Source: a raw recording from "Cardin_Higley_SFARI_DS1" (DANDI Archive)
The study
MeCP2 regulates gene expression; its loss causes Rett syndrome and its excess causes MECP2 duplication syndrome. The collection compares large-scale neocortical activity in awake, head-fixed control, MeCP2 knock-down and MeCP2 overexpression mice.

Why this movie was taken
It is one recording of many, a 59.7 s excerpt from late in a session of female mouse 114 (CRISPR MeCP2 knock-down), not chosen for what it shows. Dorsal neocortex, both hemispheres from above, possibly rotated or mirrored. GCaMP brightens with pooled activity of many cells per pixel; the authors corrected for blood flow. Left: fluorescence, fixed contrast. Right: dF/F against each pixel's clip mean, -4.8% (black) to +5.4% (white), smoothed; mid-grey is no change. Midline and rear-vein changes are likely residual blood signal; mottling is noise. 200 frames, about 0.3 s apart, each averaging 3 raw frames; every 4th image line used. No motion or bleaching correction in making the clip; scale not recorded. No stimulus listed. Wheel speed (2 s means): running at 0-12 s, near zero at 12-18 s, running at 18-28 s, near zero at 28-34 s, then running to the end, slower at 40-42 s. Face movement was lowest at 28-32 s.

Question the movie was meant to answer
Does cortical fluorescence change over the minute, where, and does any change accompany running or face movement?

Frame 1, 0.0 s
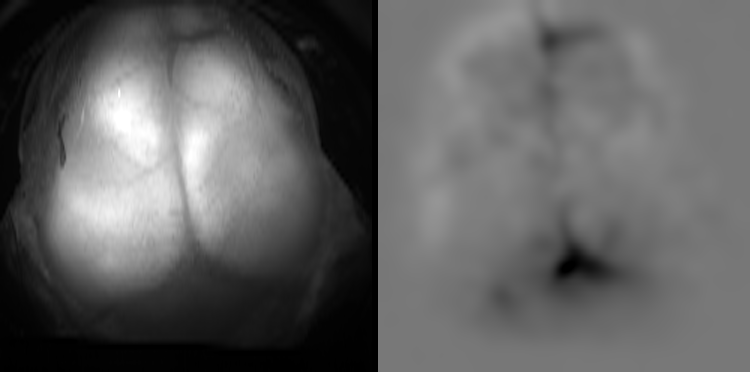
Both hemispheres of the dorsal neocortex of an awake, head-fixed mouse lie under the camera, joined at the midline where the superior sagittal sinus runs back to the venous confluence behind the cortex. Calcium enters neurons when they fire, and GCaMP brightens as it binds that calcium, so each pixel reports the pooled activity of many cell bodies, dendrites and axons. In other mice, locomotion and facial movement accompany broad cortical activation, driven partly by cholinergic and noradrenergic input and partly by movement-related signals. MeCP2 binds methylated DNA and tunes the expression of many genes; here it is knocked down, and the recording can show whether activity follows behaviour in this animal, but not what the knock-down changed without controls.

The mouse is running as the clip opens, yet most of the cortex sits close to its one-minute average, with only slight elevation along the lateral and front edges. The uneven resting fluorescence probably reflects indicator expression and optics more than activity. The strongest departure is a deep drop at the venous confluence, with a weaker one along the front midline and its side branch; these follow vessels, so they probably report leftover blood-volume signal rather than silenced neurons.

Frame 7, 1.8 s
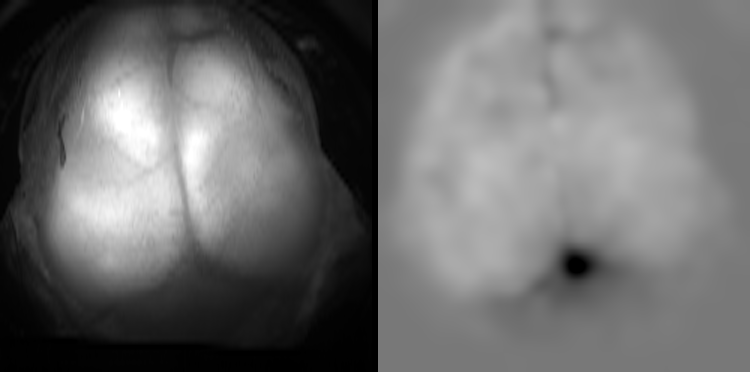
Neurons across both hemispheres become more active together while the mouse keeps running. From near its one-minute average, the cortex climbs unevenly to roughly 1.5-2% above it, with most of the gain after 0.3 s and a further step near 1.5 s. The rise is broad and nearly symmetrical, somewhat weaker in patches of frontal cortex, and no wave spreads from one area. Such synchrony suggests a shared drive, probably neuromodulatory or thalamic input together with movement-related signals. Running was already under way, so its onset does not explain the rise; a change in pace or face movement could, but the 2 s speed averages cannot resolve it.

The venous confluence stays deeply reduced but shrinks to a compact spot, and the midline deficit fades along much of its length. These vessel signals shift as the cortex brightens, so incompletely corrected blood volume could contribute to the broad rise too.

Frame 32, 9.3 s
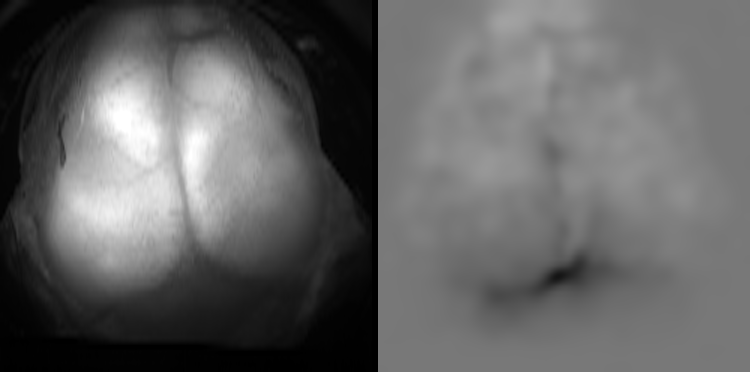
Cortical neurons do not hold one level of activity during running; their pooled calcium swings up and down every few seconds. After a brief drop to about 1% at 2.1 s, the broad elevation rebuilds to about 2.5% above average at 4.5 s, loses more than half of that within 0.3 s at 5.1 s, recovers to about 2% by 7.2-7.5 s, then sinks to about 0.3-0.5% by 8.7-9.3 s. By 9.3 s the frontal and middle cortex remains only slightly elevated, while the posterior cortex, probably including visual areas, is back near its average. Both hemispheres move largely together, which fits a fluctuating shared drive such as arousal, stride vigour or facial movement. The drop at 5.1 s comes during the fastest running so far, so running alone does not set the level, although the last fall lies in the slowest two seconds of this bout (13 cm/s, with less face movement).

The venous confluence reverses to a small excess at 3.0 and 4.5 s and is deeply reduced again at 5.1 and 6.3-6.6 s. It tends to dim when cortex dims, in the same 0.3 s at 5.1 s, so residual blood-volume signal may contribute to these swings, especially at the posterior margin. At 1.8 s, however, cortex was bright despite a deep venous deficit, so the two are not locked together.

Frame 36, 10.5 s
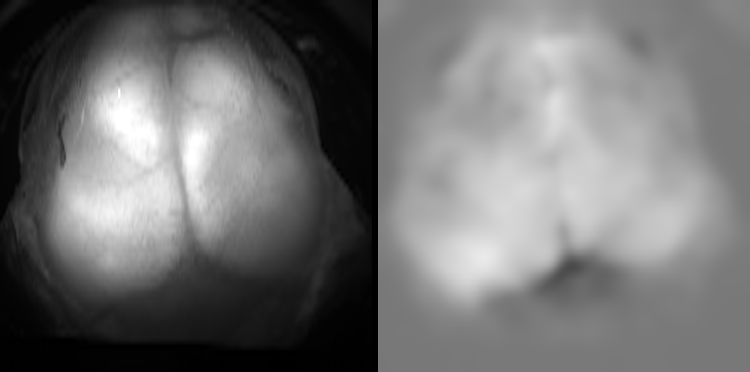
Cortical neurons across both hemispheres now surge together, in the fastest rise so far. Activity stays near 0.5% above average through 9.9 s, then jumps to about 1.8% by 10.2 s and 2.5% by 10.5 s, matching the earlier cortex-wide peak at 4.5 s but exceeding it posteriorly. Frontal cortex reaches its plateau near 2% first, by 10.2 s. The posterior-lateral cortex, probably including visual areas, goes from among the least active regions to the most active, near 4% in one hemisphere with a weaker counterpart in the other. The near-simultaneous rise fits a shared arousal or movement-related drive, with the posterior bias probably reflecting extra visual or state-dependent input. The recorded speed rises from about 13 cm/s over 8-10 s to 21 cm/s over 10-12 s, with slightly more face movement, so a quickened pace could accompany the surge, though 2 s averages cannot fix the order.

The front midline flips from a deficit at 9.9 s to an excess by 10.2 s, so vascular signal may add to the change there. The venous confluence stays reduced, however, and the gain spreads well beyond the vessels, so much of it is probably neuronal calcium.

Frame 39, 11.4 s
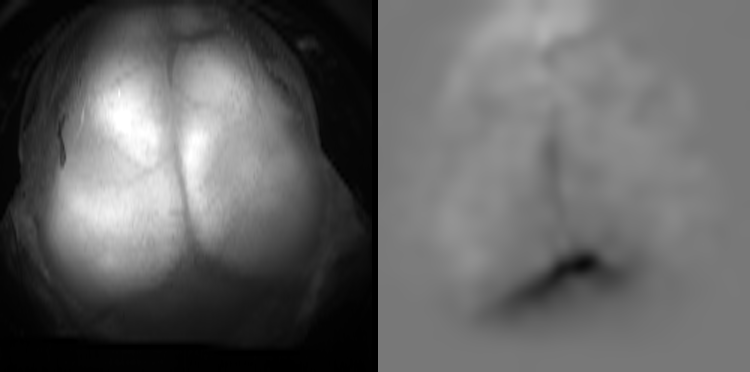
The cortex-wide surge collapses within about a second while the mouse is still recorded as running. Neurons in both hemispheres fall together, from about 2.5% above average at 10.5 s to about 1.3% at 11.1 s and 0.5% by 11.4 s. This pace fits a brief shared drive that has ended, with the fade set partly by calcium clearance and GCaMP's slow unbinding. Posterior-lateral cortex, probably visual, holds its peak longest in one hemisphere, still about 2% up at 11.1 s before it fades too. The frontal edge stays about 2% up, perhaps from lingering activity, though midline vessels may contribute. The running bout ends near 12 s, so the mouse may already be slowing, but the 2 s averages cannot show it.

The venous confluence deepens to its floor by 11.1 s, then the deficit spreads along one transverse sinus as the midline darkens. A rise in venous blood could produce this, and incomplete correction could exaggerate the cortical dimming.

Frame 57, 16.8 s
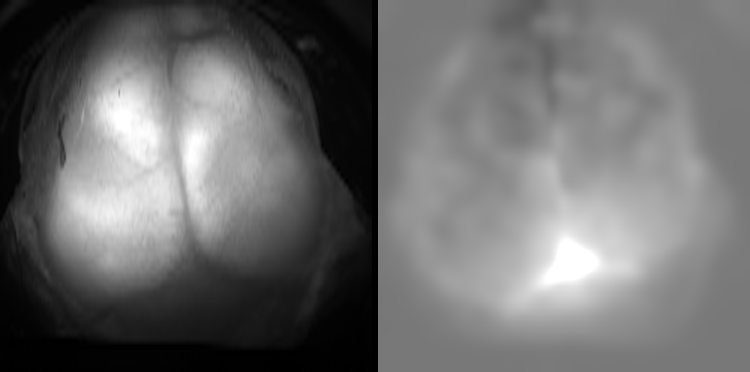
As the mouse stops running, cortical neurons settle into weaker, less uniform activity rather than falling silent. The collapse carries cortex just below average by 11.7 s; it rebounds to about 1% above at 12.3 s, then wavers between about 0 and 1%, with frontal and medial cortex near average and lateral cortex slightly above. Posterior cortex in one hemisphere briefly reaches about 1.5-2% at 15.0-15.3 s. No broad surge like that at 10.5 s recurs, which fits reduced movement-related and arousal drive at rest. But activity also dipped this low during running, so the link to stopping is loose.

The largest change follows the veins. The confluence switches from deficit to excess by 12.0 s, alternates between them, nears the top of the scale at 14.4-14.7 s and passes it by 16.8 s, with a halo over posterior-medial cortex. The front sagittal sinus meanwhile sits about 1% below average from 13.8 s. Blood shifting between these veins, perhaps from changed breathing, posture or venous pressure, could explain this; vessel outlines stay in register, so sideways brain movement explains little. The halo is therefore weak evidence for retrosplenial or visual firing.

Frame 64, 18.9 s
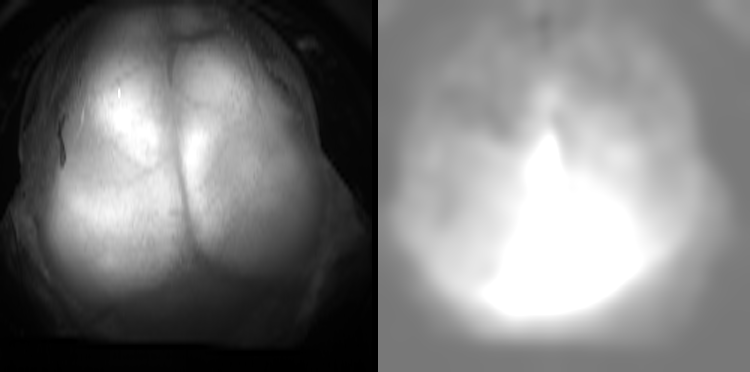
Around the recorded restart of running at 18 s, posterior cortex brightens twice, each time just after a venous flare. At 17.1 s, with the wheel still averaging 1 cm/s, neurons across posterior cortex in both hemispheres probably become more active together: the signal rises to roughly 3-4% there, about 2% in middle cortex and 1% in frontal cortex, and fades to near average by 18.0 s. The confluence had passed the top of the scale by 16.8 s, but tissue behind the cortex dims as the cortex rises, so that flare alone does not explain the event. A brief arousal could drive this without locomotion; face movement is recorded as low.

The second event starts at the venous confluence by 18.3 s, extends forward along the sagittal sinus at 18.6 s, then passes the top of the scale over posterior-medial cortex by 18.9 s. It spills behind the cortical edge, so a drop in light-absorbing blood as running begins probably contributes heavily; in other mice the large midline draining veins lose blood early in locomotion (PMC11931294). Retrosplenial and visual neurons may also be firing, but saturation hides their share. The rise of a little over 2% in lateral cortex is better evidence of neuronal activation; frontal cortex gains less.

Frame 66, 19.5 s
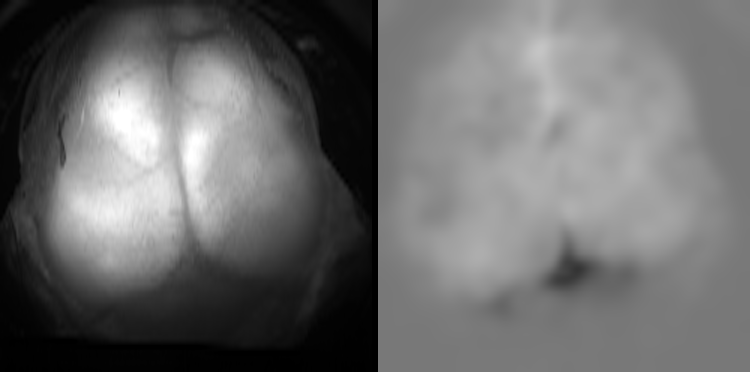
Neurons across both hemispheres stay moderately active together as running continues, once the posterior-medial flare has gone. The flare drops from above the top of the scale to roughly 3% by 19.2 s, leaving its strongest excess along the sagittal sinus, confluence and one transverse sinus. By 19.5 s the confluence has flipped to a deficit of about 2-3%, and the cortex is fairly even at about 1.5-2% above average, about 1% laterally, with frontal areas now matching posterior ones.

So brief a flare, with vessel-shaped remains that reverse sign within 0.3 s, strengthens the case for a vascular origin. In other mice the large draining veins lose blood early in locomotion, before blood volume rises in cortical arteries (PMC11931294), so a fast venous change fits better than arterial dilation. A short neuronal burst could be mixed in, since some GCaMP variants decay this quickly. The even elevation left behind is better evidence of a shared drive during running, such as arousal, although incomplete blood correction could still contribute.

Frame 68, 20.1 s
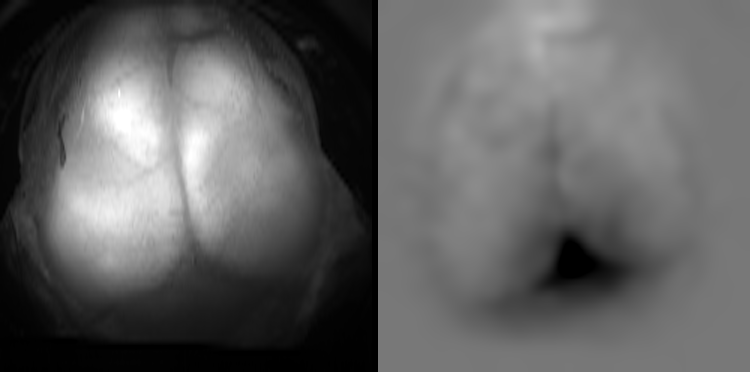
Venous signal now dominates the rear of the brain, while the shared cortical elevation fades even though the mouse keeps running. The confluence deficit reaches the bottom of the scale by 19.8 s. By 20.1 s it has widened, spreading along both transverse sinuses and, more faintly, forward along the sagittal sinus. It also darkens tissue behind the cortical edge, so it probably reflects more light-absorbing blood, not silenced neurons.

Frontal cortex falls from about 1.5% above average to about 0.9%, lateral cortex from about 1% to average, and posterior-medial cortex to average or about 1% below. Weaker neuronal drive could explain the broad fall, but the posterior-medial part is hard to separate from the neighbouring veins. The front midline and its side branch stay about 2% up, opposite in sign to the rear, as a redistribution of blood might produce. The elevation fades as the venous deficit grows, so blood signal may account for part of the fall.

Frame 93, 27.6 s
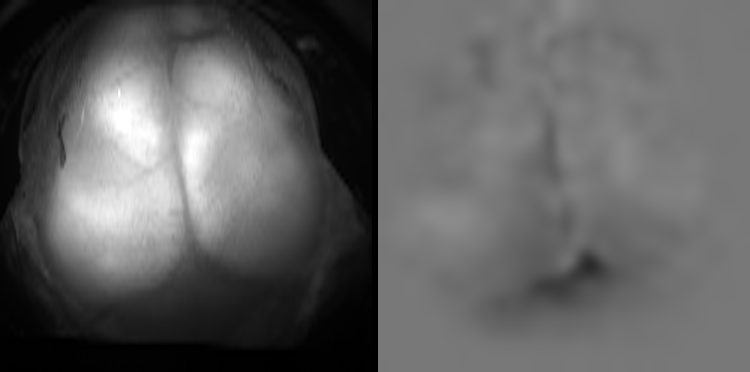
Neurons across both hemispheres probably keep rising and falling together during this running bout, with no sustained activated level. The cortex recovers to about 1.2% above average by 21.3 s, falls about 1.2% below it by 22.5 s, returns to almost 1% above at 23.7 s, most in frontal cortex, falls to 0.8% below at 24.6 s, recovers to 0.4% above by 25.2-25.5 s, and dips again by 26.4 s: roughly one swing every two seconds. Just before running stops it is near average and patchy. Since average and below-average levels both occur with the wheel turning, running alone predicts the signal poorly; fluctuating arousal, facial movement or stride vigour could drive the swings, but the 2 s averages are too slow to follow them.

The front sagittal sinus rises and falls with most of these swings, and darkens along its front half by about 2-4% at 22.5 s, so changing blood absorption shared with the cortex may contribute to several of them. The confluence follows less closely: it stays deeply reduced while cortex is bright near 24 s, and its deficit is weakest at 27.6 s, without cortical brightening.

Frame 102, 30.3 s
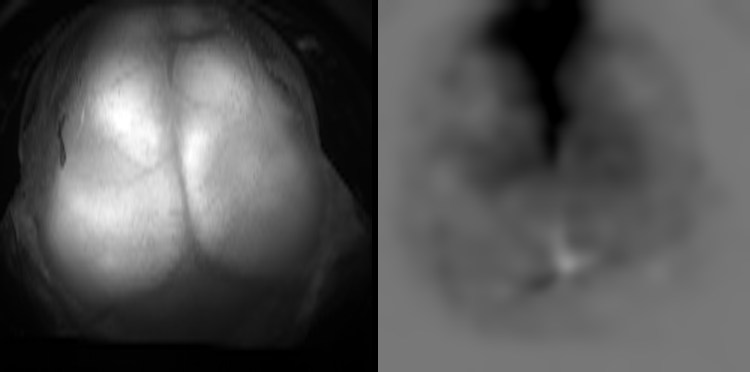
Neurons across both hemispheres probably quieten together as the mouse stops running and its face movement reaches its lowest level. Cortex slips about 0.5% below average by 28.2 s, sinks to about 1.3-1.5% below by 28.8-29.4 s and reaches 1.7% below at 30.3 s. Two roughly matching patches beside the midline in middle cortex, probably limb or trunk sensorimotor areas, reach about 2.4% below average, while lateral frontal and posterior cortex fall less. This paired pattern away from the large veins fits lost movement-related and arousal drive. The fall is clearer than at the first stop, so running and facial stillness together may matter more than the wheel alone.

The front sagittal sinus darkens within about a second of the recorded stop, from near average at 27.9 s to about 4% below at 28.8 s, then reaches the floor and widens into a wedge at the front by 30.3 s, while the confluence flips to an excess by 28.2 s. In other mice the large midline veins lose blood early in locomotion (PMC11931294), so the front sinus may be refilling as running ends. This could deepen the neighbouring medial cortical dimming.

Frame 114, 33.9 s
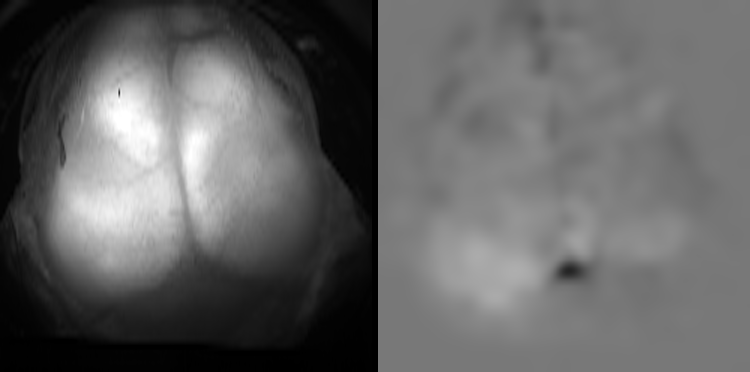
Cortical neurons probably stay quiet through most of the pause, then become more active together around the moment running restarts. Cortex reaches its low of about 2.2% below average at 31.8-32.1 s, with the paired middle patches near 3% below and lateral cortex about 1.5% below, then recovers slowly to 1% below by 33.6 s. Within the next 0.3 s it jumps to slightly above average, with posterior-lateral areas, probably visual, up about 1-2% in one hemisphere and less in the other. A similar posterior rise came before the 18 s restart. Here, however, the wheel already averages 2 cm/s over 32-34 s and face movement has doubled, so the mouse may be starting to run; the order stays uncertain.

The front sinus deficit stays at or near the floor until 33.6 s and vanishes in the same 0.3 s as the cortical jump, while the confluence excess peaks at 33.3 s and flips to a deficit. Midline veins losing blood as running starts would do this. Because medial cortex recovers in that step, blood may explain part of both the quieting and the recovery. The posterior-lateral rise away from the midline is better neuronal evidence.

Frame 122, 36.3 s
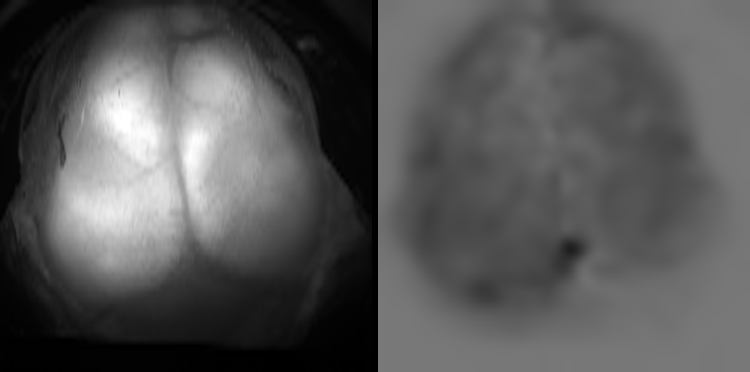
Neurons across both hemispheres probably become briefly more active together as running resumes, but the cortex then dims widely while the wheel keeps turning. At 34.2 s the elevation spreads to about 1% above average, and posterior-lateral cortex, probably visual, reaches about 1.5% in both hemispheres. It fades to near average by 34.8-35.4 s. The cortex then falls quickly, to about 0.8% below average at 36.0 s and 1.4% below at 36.3 s, deepest laterally at about 1.8%.

This dimming is shallower overall than in the still pause, but more uniform, slightly deeper laterally and without the paired middle patches, so low signal is not confined to stillness. A lull in shared drive could explain it. So could arterial dilation following the restart by a second or two, if blood correction were incomplete; in other mice blood volume in whisker cortex grows from about 2 s after locomotion begins (PMC11931294). The confluence flips from a small excess to a deep deficit between 36.0 and 36.3 s, but lateral cortex was already falling, so that vein alone does not explain the drop.

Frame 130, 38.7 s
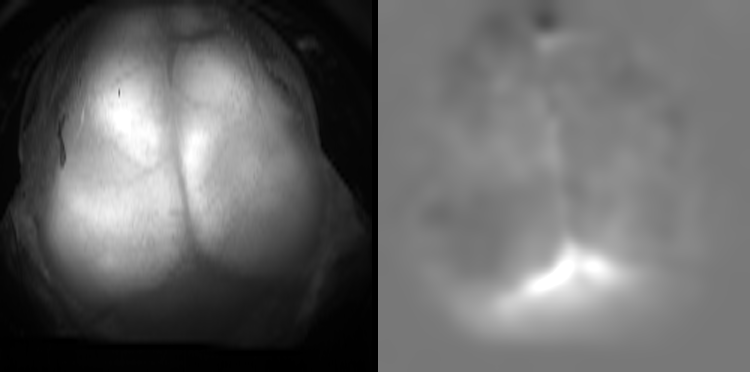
Neurons across both hemispheres probably emerge from their lull while the mouse keeps running. The lateral and posterior cortex stays about 1.5-2% below average until 37.2 s, while frontal cortex recovers first. Through 37.8-38.4 s cortex lies about 1% below average, lateral areas a little lower. In the last 0.3 s it jumps to about 0.4% above, middle cortex gaining most, about 1.5%. A return of shared drive fits the gradual part, but arterial dilation after the restart, if incompletely corrected, could also relax over these few seconds.

The venous signal reverses in the same final step. The confluence stays deeply reduced to 37.5 s, turns mixed by 37.8-38.4 s, then exceeds the top of the scale along both transverse sinuses, spilling behind the cortex. A blood shift reaching veins and cortex together could therefore produce much of the cortical jump, although a neuronal drive could coincide with it. A paired dark and bright edge at the front midline hints at a tiny local displacement. This flare comes mid-run, with no speed-up recorded, so running onset is not required.

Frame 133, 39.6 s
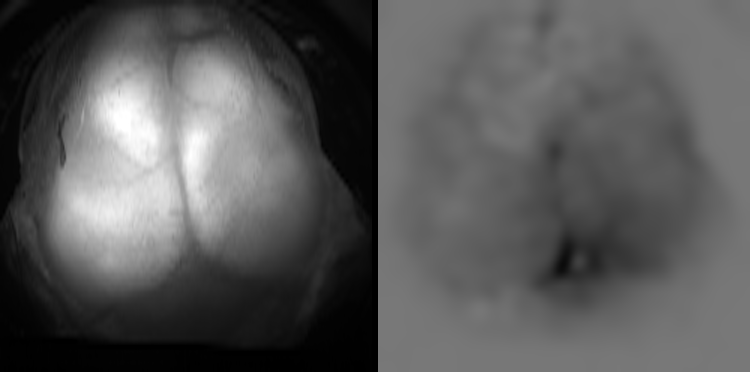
Neurons across both hemispheres probably become slightly more active, then quieten together, all while the mouse is recorded as running. Middle cortex rises to about 1% above average at 39.0 s, and the cortex is back near average by 39.3 s. Within the next 0.3 s most of it drops to roughly 1% below, and posterior-medial cortex in one hemisphere to about 2% below, while frontal cortex dims least. Loss of a shared drive could explain the broad fall, and slower running is recorded from 40 s, but the 2 s averages cannot show whether slowing came first.

The venous flare collapses by 39.0 s, leaving small adjacent excesses and deficits at the confluence that fit slight brain movement. By 39.6 s its edge reaches the floor of the scale around a small brighter core, and the deficit spreads behind the cortex and into the more strongly dimmed hemisphere. So abrupt and lopsided a drop probably includes movement or blood signal, making the posterior-medial part weak evidence of neuronal quieting.

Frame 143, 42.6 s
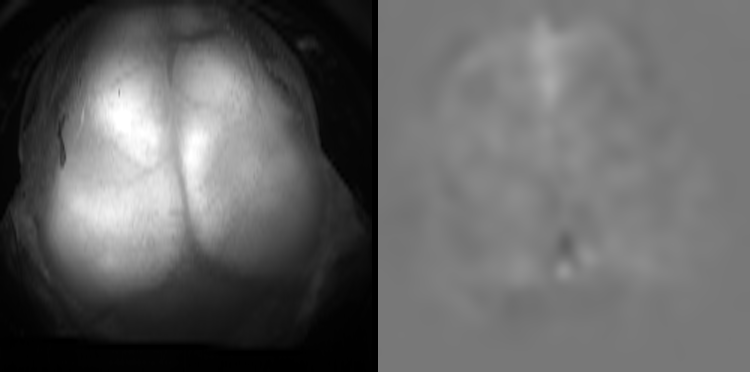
Cortical neurons may briefly quieten as the mouse runs more slowly between 40 and 42 s, but they do not settle into a lower state; the signal dips sharply and recovers. Cortex returns nearly to average by 40.2 s, slips slightly below at 40.5 s, then falls to roughly 2% below by 41.1 s, deeper in the hemisphere that dimmed more at 39.6 s. By 41.7 s it is back near average, and at 42.6 s slightly above. The dip lies within the slowest two seconds of this bout (8 cm/s), when face movement also eases, which fits a lull in shared drive. Recovery comes just before faster running is recorded, but 2 s averages cannot separate the two.

The sagittal sinus darkens to about 4% below average along its front and middle at 41.1 s, and dimming spills past the lateral cortical edge. By 42.0 s the front sinus is instead about 2% up while the confluence nears the floor; that deficit mostly clears by 42.3-42.6 s. These swift reversals favour blood redistribution as part of the signal, so neuronal quieting need not account for the whole dip.

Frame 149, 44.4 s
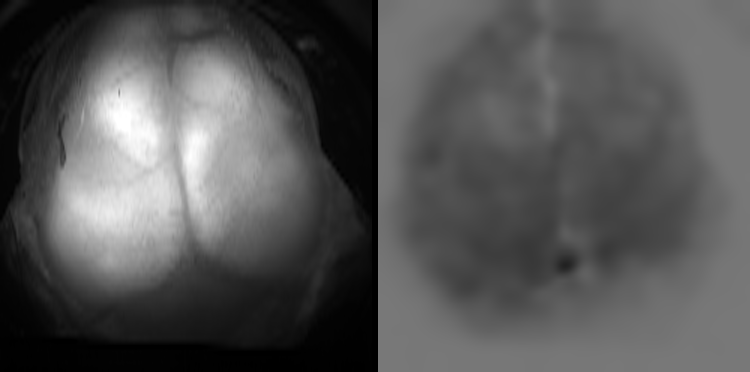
Neurons across both hemispheres probably grow less active together, although faster running is recorded from 42 s. Cortex stays near or slightly above average through 43.2 s, slips just below by 43.5 s, then falls faster, to about 1.1% below at 44.1 s and 1.6% by 44.4 s. Posterior cortex, probably including visual areas, sinks deepest, to about 2% below, while frontal cortex is spared most. A lull in shared arousal or movement-related drive fits this broad, two-sided fall, but neither running speed nor face movement is recorded as dropping much.

The front sagittal sinus fades alongside, from about 1.4% above average at 42.9 s to average at 44.1 s, so shared blood signal may contribute. The confluence instead holds almost 1% above average through 43.8 s, after the cortical fall has begun, and turns to a deficit only at 44.1 s, so it did not start the fall, though it may deepen the rear.

As near 36 s, dimming follows a recorded increase in running by about 2 s. Delayed arterial dilation with incomplete blood correction therefore remains a real alternative to neuronal quieting.

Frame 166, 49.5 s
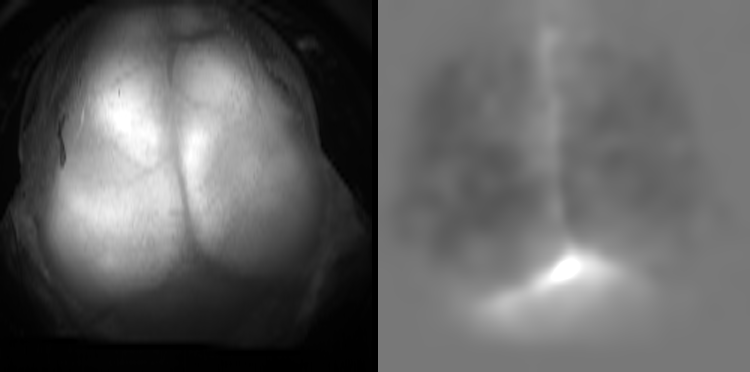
Neurons across both hemispheres probably recover only partly from their lull, then quieten slightly again while the mouse runs at its fastest in this clip. Cortex climbs from about 1.6% below its average to 1% below at 45.3 s and holds near 0.5% below from 45.6 to 47.7 s, then slips to about 0.9% below at 48.3-48.6 s and eases to 0.6% by 49.5 s, with patches in the middle and posterior cortex of one hemisphere nearer 1%. Running early in the clip came with elevated cortex, so fast running with frequent face movement does not by itself raise the level; weak shared drive fits, but uncorrected bleaching could also lower late values. No clear speed change is recorded before this second dip, so delayed arterial dilation after faster running explains it less well than the first.

The confluence flips to an excess by 45.0-45.6 s, turns mixed at 46.2 s, then stays bright from 46.5 s, reaching the top of the scale by 49.5 s and spreading along both transverse sinuses and behind the cortex. Less absorbing blood there is likely. Because cortex stays dim meanwhile, spread of this signal cannot account for the dimming.

